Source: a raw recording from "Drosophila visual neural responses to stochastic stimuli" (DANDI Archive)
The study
The authors image neurons of the motion-detection circuit in the optic lobe of living fruit flies viewing visual stimuli. They alter ion channel expression in single cell types to ask how the timing of excitatory and inhibitory inputs relates to the speed tuning of motion detection.

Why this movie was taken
It is one of many recordings collected to measure visual responses of individual cell types with and without channel manipulations. This is a female control fly, with no manipulation listed. Mi1 neurons, excitatory medulla inputs to the direction-selective T4 cells, carry GCaMP6f (brighter when calcium rises; 930 nm excitation). One grayscale fluorescence panel. The clip is an excerpt of about 60 s (raw frames 4425-5204 of 10105), with 4 raw frames averaged per movie frame, so about 0.31 s per frame, assuming the stated 13 Hz rate (a series header says 3 Hz, taken to be an error). Fast changes are therefore blurred. Light smoothing, fixed contrast; frames appear already motion-corrected, which can leave black margins or jumps. Horizontal stripes or uniform flicker are probably stray stimulus light. Scale, orientation and the stimulus shown during the clip are not recorded. The excerpt was not chosen for its content and may be uneventful.

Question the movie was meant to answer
Does the calcium signal of Mi1 neurons in a control fly change during a visual-stimulus session, and if so, where and when?

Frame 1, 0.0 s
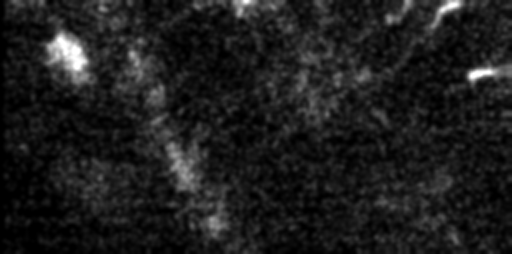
Mi1 neurons repeat once per column across the fly's medulla, each watching one small patch of visual space. From other work, photoreceptors drive the lamina neuron L1, whose synapse onto Mi1 is inhibitory (PMC6079023); the transmitter is thought to be glutamate acting on chloride channels. Light hyperpolarizes L1, so Mi1 is released from inhibition and depolarizes. Calcium then enters through voltage-gated channels, and Mi1 releases acetylcholine onto T4 dendrites in the proximal medulla. T4 combines this fast excitation with differently timed excitatory and inhibitory inputs to compute the direction of moving bright edges. The study alters ion channels to shift such timing; this unmanipulated fly shows Mi1's normal behaviour. GCaMP6f reports calcium, which follows voltage with a lag.

In this frame, a chain of arbors crosses the tissue obliquely, probably Mi1 terminals of neighbouring columns within one medulla layer. Its middle stretch is several times brighter than the unlabelled tissue between structures. A fainter, diffuse group elsewhere may be another layer of the same cells, since Mi1 branches in M1, M5 and M9-M10 (PMC3088675). The thin bright strands are probably Mi1 neurites. The much brighter compact patch on the far side of the chain is unidentified: a dense process or a cell body would both fit. Only changes over time can separate resting brightness from activity.

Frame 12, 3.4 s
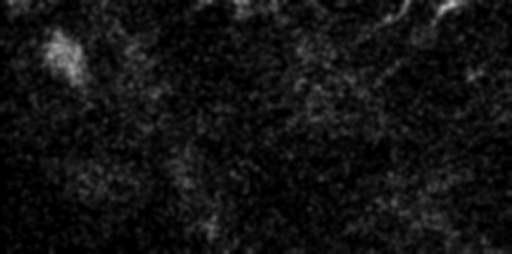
Calcium in the Mi1 arbors of the chain may be falling during these first seconds, before a brief disturbance of the whole field hides them. The middle stretch is bright at 1.5 s and drops to a little over half of that by 3.1 s, and the compact patch loses about 40% of its 0.3 s brightness over the same time. The long oblique strand is as bright at 3.1 s as at the start, so this slow fall is not simply less detected light. A darkening seen by these columns could do this: L1 depolarizes in darkness and inhibits Mi1 more strongly.

At 3.4 s everything dims within one frame, the short strand most, the patch least, and even the tissue between labelled structures. A field-wide drop of this kind is not a fall in Mi1 calcium. A jerk of the living brain while the raw frames were averaged, or a dip in detected light, explains it better. The remnants at 3.4 s are therefore not a resting level.

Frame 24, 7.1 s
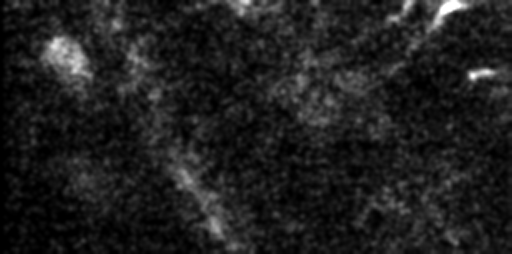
Mi1 calcium in the chain stays low from 3.7 to 6.8 s, and then the first rise of the clip begins. Through this quiet stretch the middle and lower arbors sit at about half their opening brightness, with another one-frame dimming of the whole field at 4.9 s. The short and long strands recover after each dip, while the chain does not return to its opening level. The low chain signal is therefore not explained by the tissue being out of view, and would fit Mi1 cells held inhibited by L1.

At 7.1 s the lower chain doubles within one frame and the middle stretch gains by about half. The diffuse group, the patch and the strands brighten too. Lights-on could raise calcium in Mi1 cells by relieving L1's inhibition, and if the strands are Mi1 neurites they could share it. Because the long strand almost doubles as well, this single frame cannot tell a calcium rise from a sudden gain in focus or detected light.

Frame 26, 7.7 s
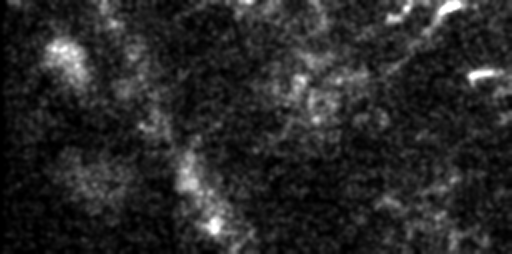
Calcium is now probably rising in the Mi1 arbors of the chain. From 7.1 to 7.7 s the middle and lower stretches climb by another 60 to 70% and the diffuse group by a similar amount, while the long strand peaks at 7.4 s and then stops gaining and the compact patch adds only about a tenth. The brightest spot lies near the chain's lower end, and the lower arbors rise slightly ahead of the middle ones. This uneven change would fit calcium entering Mi1 cells whose columns have just seen a brightness increase; from other work, Mi1 calcium rises at light onset (PMC13211874).

The diffuse group rising with the chain would fit two layers of arbors belonging to the same Mi1 cells. The knots and small rings that become visible sit where faint versions of them already lie, so they probably stand out because the arbors are brighter. A small gain in focus could still add to the change, since the strands brightened sharply just before.

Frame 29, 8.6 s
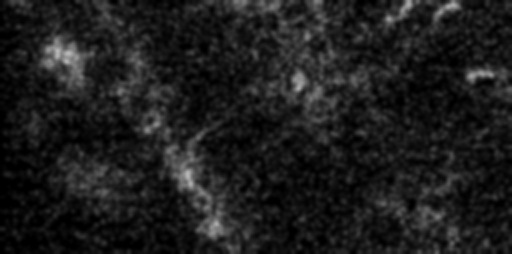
The Mi1 arbors keep a raised calcium signal through this interval, although a shared dimming cuts into it at the end. The middle stretch peaks at 8.0 s, about three times its earlier low, and the lower chain has begun to decline. By 8.6 s chain, diffuse group, patch and strands have all dimmed, with part of the drop within one frame. A loss shared this widely is not a clean calcium decay, and probably includes tissue movement or less detected light.

The structures do not all return to the same place, however. At 8.6 s the long strand has fallen below its brightness before the rise, while the middle and lower chain are still about twice their earlier low. That remaining excess favours calcium still raised in the Mi1 terminals, rather than a chain that had merely come into focus. A fine side process now runs from the chain toward the diffuse group, probably a Mi1 axon joining two layers of arbors. A partial calcium fall, as L1 inhibits Mi1 again, could lie within the shared dimming.

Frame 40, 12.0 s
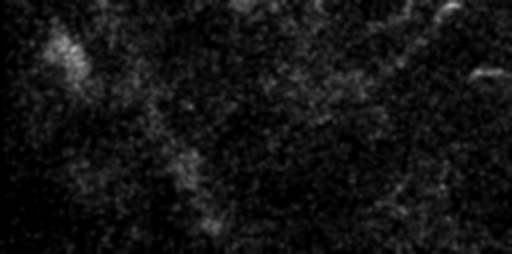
The Mi1 arbors regain signal and then lose it, a second hump on the same raised state rather than a separate event. After a dip at 8.9 s the middle and lower chain climb over about 1.5 s to a second maximum near 10.2 to 10.5 s, when the diffuse group is also brightest. The upper chain fades by 10.8 s. The middle stretch holds until 11.4 s and then falls by about 40% in 0.6 s, while the lower chain declines more gradually. The whole raised state, from 7.1 s, has lasted about 4 s.

From other work, Mi1 calcium shows a transient and then a sustained plateau during a long light flash, and returns to baseline at light-off (PMC13211874), so several seconds of raised calcium would be normal for this cell. The strands follow a different course: the long strand is near its low level for most of this time. By 12.0 s the short strand has dimmed too, so the last frame probably exaggerates the low.

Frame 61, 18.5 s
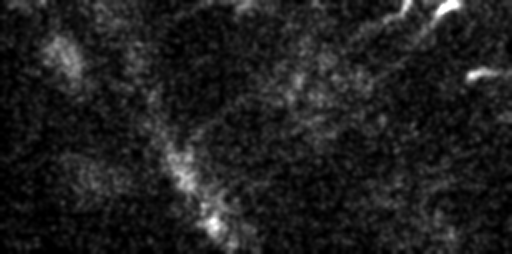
Mi1 calcium probably rises a second time, beginning about 10 s after the first rise. Until 16.9 s the chain stays low, with brief dimmings of the whole field at 12.3, 14.2 and 16.0 to 16.3 s. The lower arbors then lead, doubling from 17.2 to 17.8 s, and the middle stretch follows by about 0.4 s and is strong by 18.5 s. The compact patch stays level and the upper chain changes little. This fits calcium entering Mi1 arbors in a subset of columns as L1's inhibition is lifted there.

Focus explains it poorly. At 15.7 and 16.6 s the strands are at least as bright as during the rise, yet the chain remains low, so a well-focused view alone does not light it up. The fine process between the chain and the diffuse group shows again as both strengthen, as expected if one set of Mi1 cells feeds both. The lead of the lower arbors might reflect the order in which neighbouring columns were stimulated, although only a short stretch of the chain is involved.

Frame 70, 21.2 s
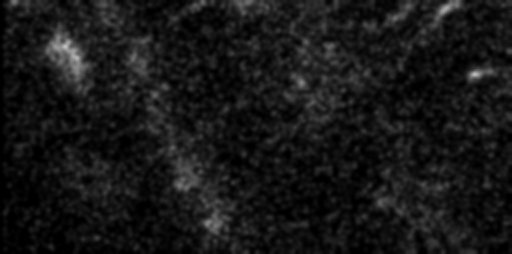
The second rise in Mi1 calcium wanes and ends after about 3.5 s, so it lasts nearly as long as the first. The lower arbors decline slowly from 18.5 s but stay the brightest part of the chain, while the middle stretch sags by 20.0 s and partly returns at 20.3 s. At 20.3 s the upper chain also brightens briefly. The lower chain then loses nearly half its signal from 20.3 to 21.2 s, and two faint clumps remain near their earlier positions, as expected if calcium is cleared from the same Mi1 arbors when L1 inhibits them again.

The compact patch gains a little as the chain wanes and is back near its usual level at 21.2 s, so it does not share the chain's time course. The short strand fades at 19.4 to 20.0 s while the lower arbors are still bright, so the two are not locked together. It brightens and fades with the chain from 20.3 s onward, so part of that last fall could still be movement.

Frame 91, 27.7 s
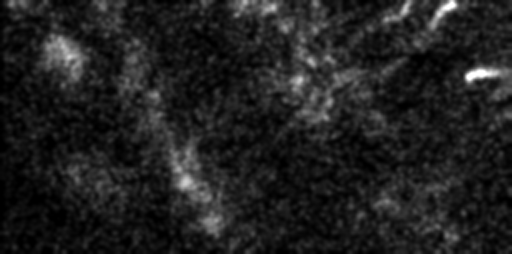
Mi1 calcium stays low in the chain for about 5 s and then begins a third rise, again about 10 s after the one before. The chain settles from 21.8 s onward. Between 23.4 and 24.0 s the strands are bright, at times as bright as during a rise, while the chain does not follow, so the low is not just poor focus. At 26.5 s the whole field dims sharply for one frame, including the tissue between structures, and this is not a further fall in Mi1 calcium.

From 26.8 to 27.7 s the middle stretch climbs by more than half and, this time, leads the lower arbors. The diffuse group gains strongly over the same second. From other work, each Mi1 cell branches in several medulla layers (PMC3088675), so lights-on could raise calcium in both sets. The short strand also becomes very bright, and it may be a Mi1 neurite sharing the calcium or a sign that sharper focus contributes. The compact patch changes little.

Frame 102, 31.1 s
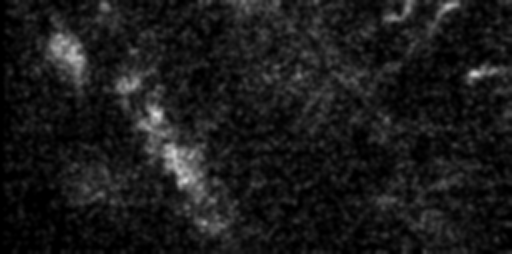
The third rise in Mi1 calcium reaches its peak and holds, the strongest so far in the middle stretch. The middle arbors climb to about three times their low level at 29.2 s and stay well above it through 31.1 s. The lower arbors peak around 28.9 s and again at 30.5 s before dimming at 31.1 s, and the upper chain, little involved in the second rise, is brightest at 30.8 s. A bright pattern crossing visual space could raise calcium in neighbouring columns at different times, but the lower arbors' two peaks give no orderly sweep.

The strands do not follow. The short strand is weaker than at 27.7 s while the chain is at its brightest, so the chain's plateau is not a gain in focus. The diffuse group is bright at 28.9 s, recovers at 30.2 s and then falls back by 31.1 s, ahead of the middle chain; the two layers may differ in timing, or tissue movement may affect the group more. The compact patch stays nearly steady apart from one brighter frame at 30.2 s.

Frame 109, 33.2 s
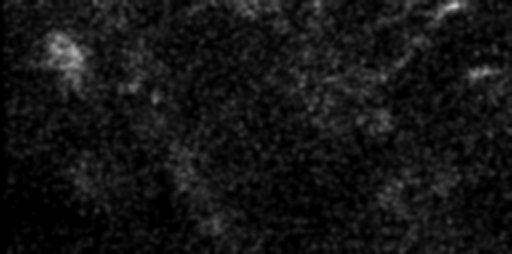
The Mi1 arbors in the chain lose their signal over about a second, giving the clearest candidate calcium decay so far. The middle stretch and lowest arbors are bright together at 31.7 s, fall at 32.0 s and dim further by 32.6 s, while the compact patch changes little and the strands stay bright. The middle stretch and lower end remain recognisable as they fade, as expected if calcium is cleared from the same Mi1 arbors, perhaps because L1's glutamate closes off their excitation again. The pace suits GCaMP6f better than the single-frame drop at 8.6 s did.

Motion of the medulla still contributes: the short strand becomes hooked at 32.6 s and then dims, and a longer stretch of the oblique strand is visible. Loss of focus may therefore deepen the final low at 33.2 s. The diffuse group recovers only slightly at 31.7 s and does not share the chain's large fall, so any calcium change is clear only in the chain.

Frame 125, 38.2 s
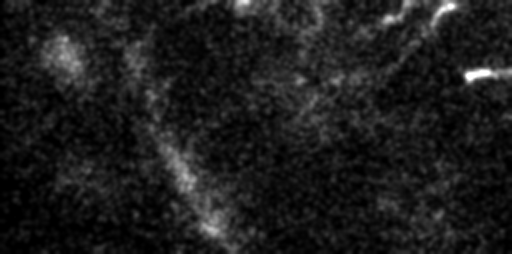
Mi1 calcium stays low in the chain for about 4 s and then begins a fourth rise, again about 10 s after the previous one. At 34.2 s the whole field dims for one frame, and the return that follows only brings the chain back to its low level. At 36.6 s the long strand and diffuse group are bright while the middle and lower chain gain only slightly, so good visibility alone does not raise them. The chain's real gain starts at 37.2 s, when the lower arbors jump by about 70% in one frame, and the middle stretch follows by 38.2 s. That order, lower end before middle, matches the second rise. It would fit L1's inhibition lifting in one group of columns slightly before its neighbours.

The short strand brightens over the same second and could be a Mi1 neurite carrying the same calcium, or could show sharper focus. The compact patch dims as the chain rises, and the upper chain changes little, so this is neither a general gain in detected light nor an event in every labelled structure.

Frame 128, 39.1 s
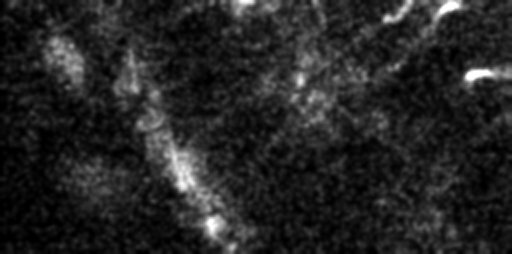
The fourth rise in Mi1 calcium takes a second step, and the chain brightens sharply within one frame. The middle and lower arbors are already raised and level at 38.5 and 38.8 s; at 39.1 s the middle stretch gains about 80%, the lower end about 40%, and the upper chain joins by about 70%. The short strand stays bright throughout, so it does not account for the jump. Calcium entering Mi1 across several columns as L1's inhibition falls further could do this within one frame of 0.3 s.

Part of the jump is shared, however. The long strand, the diffuse group and even the tissue between structures brighten in the same frame, and fine structure stands out: parallel fibres in the middle stretch, a ring above them and a tapering profile in the upper chain. The brain probably moved less while these raw frames were averaged, which adds to a calcium rise that is larger in the middle chain than anywhere else except the upper chain. The compact patch gains little.

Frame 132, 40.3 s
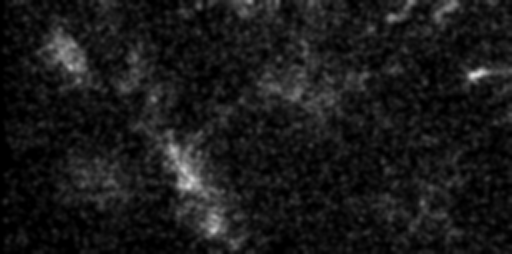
Mi1 calcium remains high in the middle stretch while the upper chain returns toward its low level, so the fourth rise outlasts the sharp frame at 39.1 s. The middle arbors are brightest at 39.7 s and still more than twice their low level at 40.3 s. The lower end declines steadily, and the upper chain is weak again by 39.7 s. Calcium could be clearing from the upper columns first, as L1 inhibits their Mi1 cells again.

The strands dim throughout, and by 40.3 s the long strand has less than half its 39.1 s brightness and the short strand about half, without the middle stretch going with them. The raised middle chain is therefore not a matter of focus, although loss of detected light or movement probably contributes to the final frame. The fine process from the chain toward the diffuse group is clearest at 39.7 to 40.0 s, when the middle stretch is strongest. It may be a Mi1 axon linking two layers and carrying the same calcium. The compact patch dims slightly.

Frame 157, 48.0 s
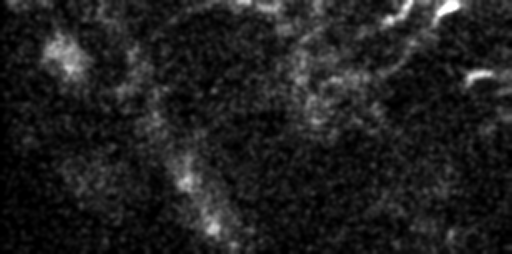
The fourth rise in Mi1 calcium ends, the chain stays low for about 4 s, and a fifth rise begins at 47.7 s, again about 10 s after the last. The middle stretch is still strong at 41.2 s, then loses more than half its signal by 43.1 s while the compact patch holds steady. From 43.1 to 47.4 s the middle and lower arbors are flat and faint, a low of the same kind as the earlier ones. A dark phase, with L1 keeping Mi1 inhibited, could do this.

The strands separate focus from calcium here. The long strand is bright at 42.5 to 42.8 s, at 45.5 s and especially at 47.1 s, nearly as bright as at 48.0 s, yet the chain stays low until it roughly doubles at the lower end and gains by half in the middle at 47.7 s. Good visibility was therefore present before the chain rose, which favours calcium entering Mi1. The diffuse group brightens with the chain, as expected if it is another layer of the same cells.

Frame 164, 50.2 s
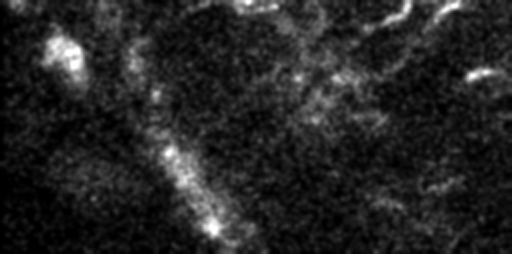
The Mi1 arbors of the chain hold and extend the fifth rise, and the compact patch strengthens with them for the first time since the opening seconds. The lower chain brightens to 48.6 s, sags at 49.2 to 49.5 s and then regains signal, while the middle stretch climbs steadily to its highest at 50.2 s. The compact patch climbs by about 60% from 48.3 to 50.2 s. Over that time the short and long strands weaken, so neither more detected light nor a shared gain in focus explains the patch's climb. If the patch is part of a Mi1 cell, calcium could be accumulating there as well; it did not do so in the preceding three rises, so its link to the chain is loose.

At 50.2 s patch, chain, diffuse group and long strand all step up together and look crisper, which suggests that the brain moved less during that frame. The steady part of the climb in the middle stretch came before this and is better explained by calcium staying raised in Mi1 as L1's inhibition remains low.

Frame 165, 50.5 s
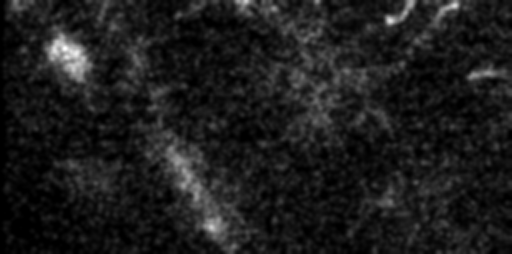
The Mi1 arbors of the chain lose more than a third of their signal within one frame, but this drop is shared and is not a clean calcium decay. The bright spot at the top of the middle stretch almost disappears, the upper chain fades, and the lower end dims but stays recognisable. The short and long strands lose as large a fraction as the chain, and the diffuse group loses slightly less and blurs. Such a common loss is not expected from calcium leaving Mi1 terminals alone. A jerk of the brain while the raw frames were averaged is more likely, and it suggests that the peak at 50.2 s was partly an unusually still frame.

The middle and lower chain remain about twice as bright as in the low before this rise, so calcium in these Mi1 arbors is probably still raised. The compact patch keeps about 80% of its brightness, as a thick structure would if it were less affected by small movements than thin neurites are.

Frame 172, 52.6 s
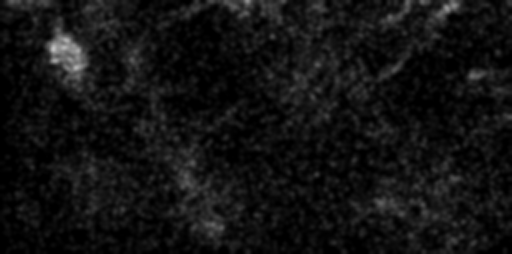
The fifth rise in Mi1 calcium ends about 4 s after it began, with one of the clearer decays of the clip. After the shared dip the middle stretch recovers by 50.8 s and is equally strong at 51.1 s, so this is the same raised state and not a new event. It then loses about half its signal by 52.3 s, and the lower arbors decline alongside. The compact patch stays level through 52.3 s and the long strand is slightly brighter at 52.3 than at 51.1 s, so the fall is not a general loss of light or focus. Calcium clearing from these Mi1 arbors as L1 inhibits them again would fit.

A fall spread over 1.2 s is slower than GCaMP6f needs, so Mi1's excitation may itself have declined gradually. At 52.6 s the whole field dims, including patch and strands, and the near-loss of the chain in that last frame is partly this shared effect.

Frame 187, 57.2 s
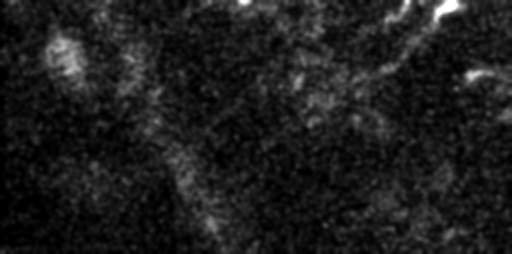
Mi1 calcium stays low in the chain through this interval, the quiet phase between rises. The middle and lower arbors remain near their lowest levels from 52.9 to 56.9 s. Brightness flickers slightly from frame to frame, with nothing in the chain that stands out as a response, and at 56.3 to 56.9 s the whole field is dim. The long strand is clearly bright at 55.1 and 56.0 s, and the compact patch holds its usual level through most of the interval, so the structures were visible while the chain stayed faint. Mi1 cells held inhibited by L1 would look like this.

At 57.2 s the chain, including its upper part, brightens together with the diffuse group and both strands. The strands gain at least as much as the chain, and the long one traces continuously toward the diffuse group, so it is probably a neurite serving those arbors. This one frame looks mainly like recovery from the shared dimming; a calcium rise would have to show as a further gain in the chain without the strands.

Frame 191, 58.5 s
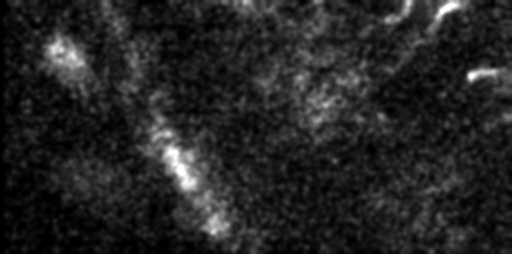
A sixth rise in Mi1 calcium is under way, about 10 s after the fifth, and it is strongly local. The lower end leads, gaining from 57.5 to 57.8 s and then holding, while the middle stretch climbs more slowly and almost doubles within one frame at 58.5 s. The upper chain gains little. The compact patch and both strands barely change from 57.8 to 58.5 s, so neither more detected light nor a gain in focus explains the jump. Calcium is probably entering Mi1 in a few columns as local brightening lowers L1's inhibition there.

The lower end also preceded the middle stretch in most earlier rises, by up to about 0.8 s, so the order may be systematic. It could reflect neighbouring columns being stimulated in turn, although two stretches are too few to show a sweep. The diffuse group and the fine process joining it to the chain are brighter at 58.5 s than at 57.5 s, as expected if another layer of the same Mi1 cells takes part. Without stimulus timing, the cause of the rise remains a guess.

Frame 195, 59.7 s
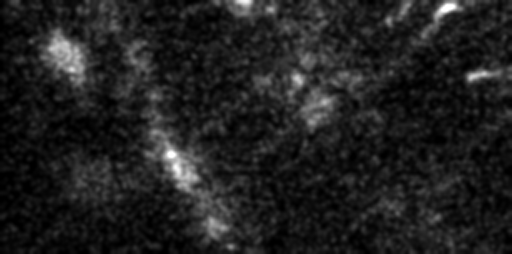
The sixth rise in Mi1 calcium peaks in the middle stretch and begins to decay, but it has not ended when the clip stops. The middle arbors reach the highest level of the minute at 58.8 s, about five times their preceding low, and then fall by roughly a third by 59.7 s, still more than three times that low. A rise within a frame or two and a slower fall would suit GCaMP6f: calcium enters Mi1 in a few columns, then starts to clear as excitation declines.

The peak frame is probably lifted a little by stillness of the brain, since the diffuse group, patch and long strand brighten with it. The short strand dims by a similar fraction during the decay, so that fall is less clean than the rise. The upper chain changes much less in absolute brightness than the middle stretch. Over this minute Mi1's signal has risen in the same stretch of the chain about every 10 s and stayed up for about 4 s. That regularity suggests a repeated drive, most simply the visual stimulus, but its timing is not recorded.

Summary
Mi1 neurons relay brightness increases to T4. From other work, light reduces L1's inhibition of Mi1 (PMC6079023); Mi1 then depolarizes, calcium enters and acetylcholine excites T4 dendrites. Here, Mi1 arbors along an oblique chain, probably one medulla layer, raised their GCaMP6f signal six times, beginning near 7.1, 17.5, 27.7, 37.8, 47.7 and 57.5 s. The first five rises lasted 3.4 to 4.6 s, with quiet phases of about 6 s between them; the last was still decaying when the clip ended. The middle stretch rose 1.7- to 3.5-fold and the lower end 2.3- to 2.9-fold. The diffuse group, joined to the chain by fine processes and probably another layer of the same cells, rose less in the same phases. The compact patch, the neighbouring arbors and the long strand changed little by comparison. The lower end usually rose up to 0.8 s before the middle. Brief one-frame dimmings of the whole field, such as at 4.9, 14.2, 26.5 and 34.2 s, are movement or lost light, not calcium. No lasting trend appeared in the chain.

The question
Yes: the Mi1 signal changes, mainly in the chain's middle stretch and lower end, about every 10 s. Calcium is the best explanation. The same structures are seen in the same places in bright and dim phases, so the sampled plane was much the same. The strands were bright at 15.7 and 47.1 s while the chain stayed low. The chain also fell from 31.7 to 32.3 s and from 51.1 to 52.3 s while strands and patch changed much less. The regular timing suggests a repeated visual stimulus; Mi1 calcium is known to stay raised throughout a 5 s light flash (PMC13211874). Stimulus times are not recorded, so this link is inferred. Some strands also brighten with a weaker 10 s rhythm, slightly ahead of the chain, so a small rhythmic movement cannot be excluded.

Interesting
1. Only part of the chain follows the 10 s rhythm strongly; the upper chain is weaker and less regular, and a second group of neighbouring arbors hardly takes part. The active stretch may mark the columns whose receptive fields met the stimulus. Confidence is moderate. Test by mapping receptive fields along the chain and aligning the rises to logged stimulus times.

2. The compact patch lost about 40% of its signal in the first 3 s, mostly stayed level, and climbed by about 60% from 48.3 to 50.2 s. It may be a Mi1 cell body or dense process with its own calcium course, or not Mi1 at all. I am fairly sure of the mismatch with the chain, but not its cause. Test with a depth stack and a calcium-insensitive red marker in Mi1.

3. In five of six rises the lower arbors led the middle stretch. A pattern moving across the eye, or slower responses in some columns, could produce this order. Confidence is low, because the lead varies and one frame lasts 0.3 s. Test at a higher frame rate with edges moving in opposite directions: a stimulus cause predicts that the order reverses.

